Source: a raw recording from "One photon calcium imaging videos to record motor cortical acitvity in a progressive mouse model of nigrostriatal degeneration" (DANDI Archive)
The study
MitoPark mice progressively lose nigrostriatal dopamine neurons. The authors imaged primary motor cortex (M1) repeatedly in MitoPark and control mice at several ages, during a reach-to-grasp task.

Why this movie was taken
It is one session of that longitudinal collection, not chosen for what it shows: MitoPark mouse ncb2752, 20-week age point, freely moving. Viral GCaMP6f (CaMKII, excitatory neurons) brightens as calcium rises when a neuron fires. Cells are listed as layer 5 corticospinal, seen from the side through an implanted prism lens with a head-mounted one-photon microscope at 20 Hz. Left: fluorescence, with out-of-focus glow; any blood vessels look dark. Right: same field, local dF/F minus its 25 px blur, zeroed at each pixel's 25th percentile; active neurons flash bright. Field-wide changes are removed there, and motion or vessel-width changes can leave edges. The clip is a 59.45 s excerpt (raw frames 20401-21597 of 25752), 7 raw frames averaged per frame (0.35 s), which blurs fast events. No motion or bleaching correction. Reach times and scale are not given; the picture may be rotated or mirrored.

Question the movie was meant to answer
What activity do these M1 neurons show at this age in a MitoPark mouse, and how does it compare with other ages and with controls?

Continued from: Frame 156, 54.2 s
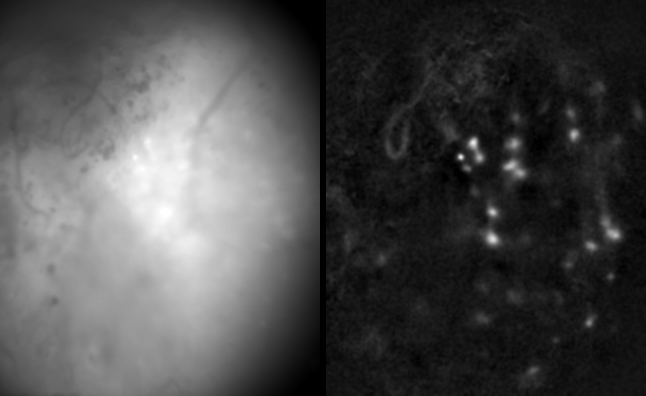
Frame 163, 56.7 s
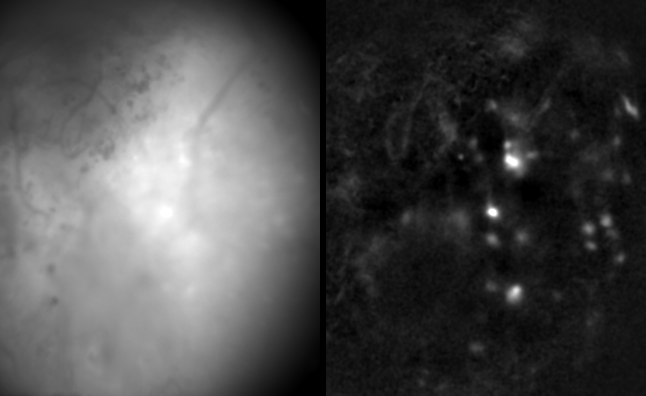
M1 activity contracts from many excitatory neurons to three strong ones. The knot near the tangled vessels fades together over about 2 s, leaving only a faint spot; after its staggered onset, this common decline fits loss of a shared local input, with calcium clearance following. The cluster near the far edge also weakens.

In the lower pair, the bottom cell dims steadily from 54.9 s while the one above it strengthens by 55.3 s and stays high, another neighbour handover. Beside the long vessel, one neuron climbs between 55.3 and 56.7 s, overtaking the cell above it. A third, farther down, appears by 56.0 s and keeps rising. All three show in raw fluorescence, supporting renewed firing.

The vertical glow near the far edge becomes two parallel streaks above somata at 54.6 s and lingers after the vessel loop disappears, which modestly favours dendrites over movement. The fan-shaped glow returns by 55.3 s without that loop, so neurites are likelier there too. The slash at the far edge remains ambiguous.

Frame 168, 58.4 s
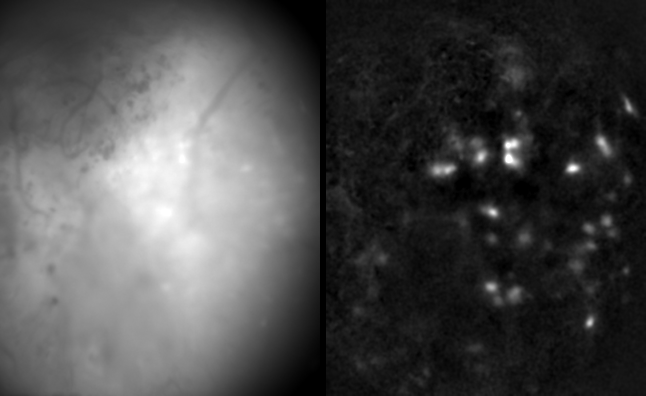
M1 activity expands again: the contraction to three strong cells lasts under a second before excitatory neurons on both sides of the long vessel are recruited. Toward the tangled small vessels, an elongated signal, probably two or more adjoining somata, and a compact neighbour emerge at 57.4 s and reach a plateau by about 58.1 s. Above the vessel-side leader, a small neuron that was strong near 55.6 s fires again alongside it and gains a side lobe, probably another cell. Beyond the vessel, a neuron appears at 57.7 s and is very bright by 58.4 s, in raw fluorescence too, so its firing is well supported. Several onsets fall within about a second, one of the tightest groupings so far; a shared drive could explain it, though chance coincidence is not excluded.

Two former leaders weaken. The neuron farther down that was rising at 56.7 s fades as the cell beside it brightens, and the central soma dims as a side extension appears, either an adjoining cell or a process.

The vessel loop fades while the recruits stay bright, which favours calcium over movement. The elongated signal condensing from haze near the far edge could be a soma or neurite.

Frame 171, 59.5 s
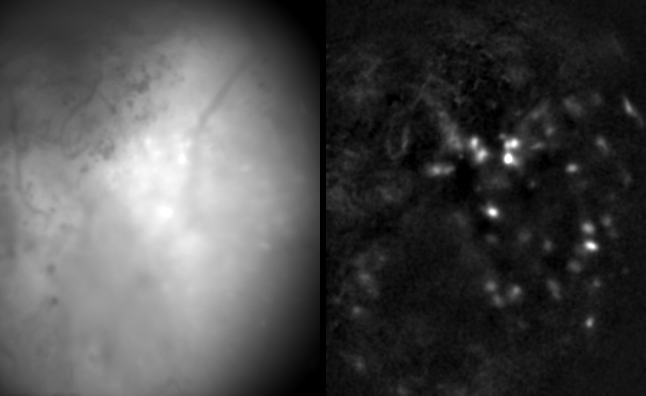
M1 activity stays high and extends toward the far edge in the clip's last second, as excitatory neurons there join stepwise and some recent recruits quieten. In the edge cluster, one cell brightens by 58.8 s; the one below it climbs from then to 59.5 s, becoming the brighter of the two and visible in raw fluorescence. In the knot near the tangled vessels, the compact soma active near 24 and 54 s brightens again. The neuron beyond the long vessel fades steadily after 58.4 s, suggesting a brief burst followed by calcium clearance, and the elongated signal above it declines too.

The vessel-side leader stays bright, probably through repeated firing. The central soma recovers as its side extension disappears, favouring an adjoining cell or process that went quiet. Vessel outlines at 59.5 s suggest movement, so the streaky glows nearby are uncertain.

Across this minute, M1 shows sparse, shifting activity in which many of the same neurons return. Onset times do not coincide more than independent firing would allow, so a common drive is not shown. Whether dopamine loss alters the pattern requires reach timing, other ages and controls.

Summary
Excitatory M1 neurons, listed as layer 5 corticospinal cells, carry motor commands toward the spinal cord. Firing admits calcium and brightens GCaMP6f, and the signal fades as firing stops and calcium is cleared. In MitoPark mice, dopamine loss probably reaches these cells indirectly, through basal ganglia-thalamic output and reduced cortical dopamine. In another dopamine-depletion model, thalamic excitation of such pyramidal tract neurons is reduced (PMC10446482), as is their own excitability (PMC12325672).

Activity was sparse at 0.0 s and grew by well over half by about 6 s as neurons joined stepwise. It then passed between small sets of cells, with high periods near 6, 23-26 and 58-59 s and low ones near 17.5 and 40-47 s. One edge neuron was strongly active in two waves, peaking at 3.8 and 9.4 s, and fired again at 25.9 s. Another stayed bright at 12.2-16.1 s and returned at 28.3-32.9 s. About a third of the active cells had more than one clear event, in changing company. Shared drive combined with cell-specific inputs or thresholds could explain this, but the inputs were not seen, and onsets coincided no more than expected for independent cells.

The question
The movie answers this partly. It shows that many excitatory neurons in this 20-week MitoPark mouse remain active, in sparse, changing sets that reuse some of the same cells. The frames at 0.0, 16.1, 30.8, 47.9 and 59.5 s show different leading cells, several of them also visible in raw fluorescence. Some keep their signal for seconds, while others flare briefly.

It does not answer the comparison with other ages or controls. One-minute clips treated the same way give a median of 5 strongly active spots at a time here, 6 in this mouse at 18 weeks, 7 and 2 in two 20-week controls, and 2 and 13 in two other 20-week MitoPark mice. The spread within each group is larger than any difference between them, and it also depends on expression and focus. Reach times are missing, and dF/F is not a spike rate. Tissue shifts, largest at 3.5-6.3 s, make faint signals beside vessels uncertain.

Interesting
1. The same neurons return. One beside the long vessel led near 0.7, 23.4, 38.5 and 52.5 s, another peaked near 13.3, 19.2, 30.8 and 49.0 s, and two cells in the vessel-side knot were active together near 24-25 and 53-54 s. I am fairly sure of the returns, since positions match, but unsure of the cause; each could mark a repeated movement. Test by aligning 20 Hz traces to reaches and head acceleration over the whole session.

2. Close neighbours often seem to hand over activity, as at 24.1-25.2 and 51.1-53.2 s, but this is no more frequent than chance: 40 neighbour handovers against about 37 (26-49) when each cell's timing is shuffled. Local inhibition is therefore not needed, and background subtraction also makes neighbours look opposed. A real effect in fewer than about a fifth of cases could be missed. Test with source extraction and two-photon imaging over longer recordings.

3. Signals are slow. About nine in ten events take a second or more to fall by half, so brief bursts and sustained firing are hard to separate below about 2 s. The edge cell's rise to 3.8 s and its second wave to 9.4 s are too long for one burst, so sustained firing is likely there. Test with electrophysiology alongside imaging, comparing event durations across ages and genotypes.

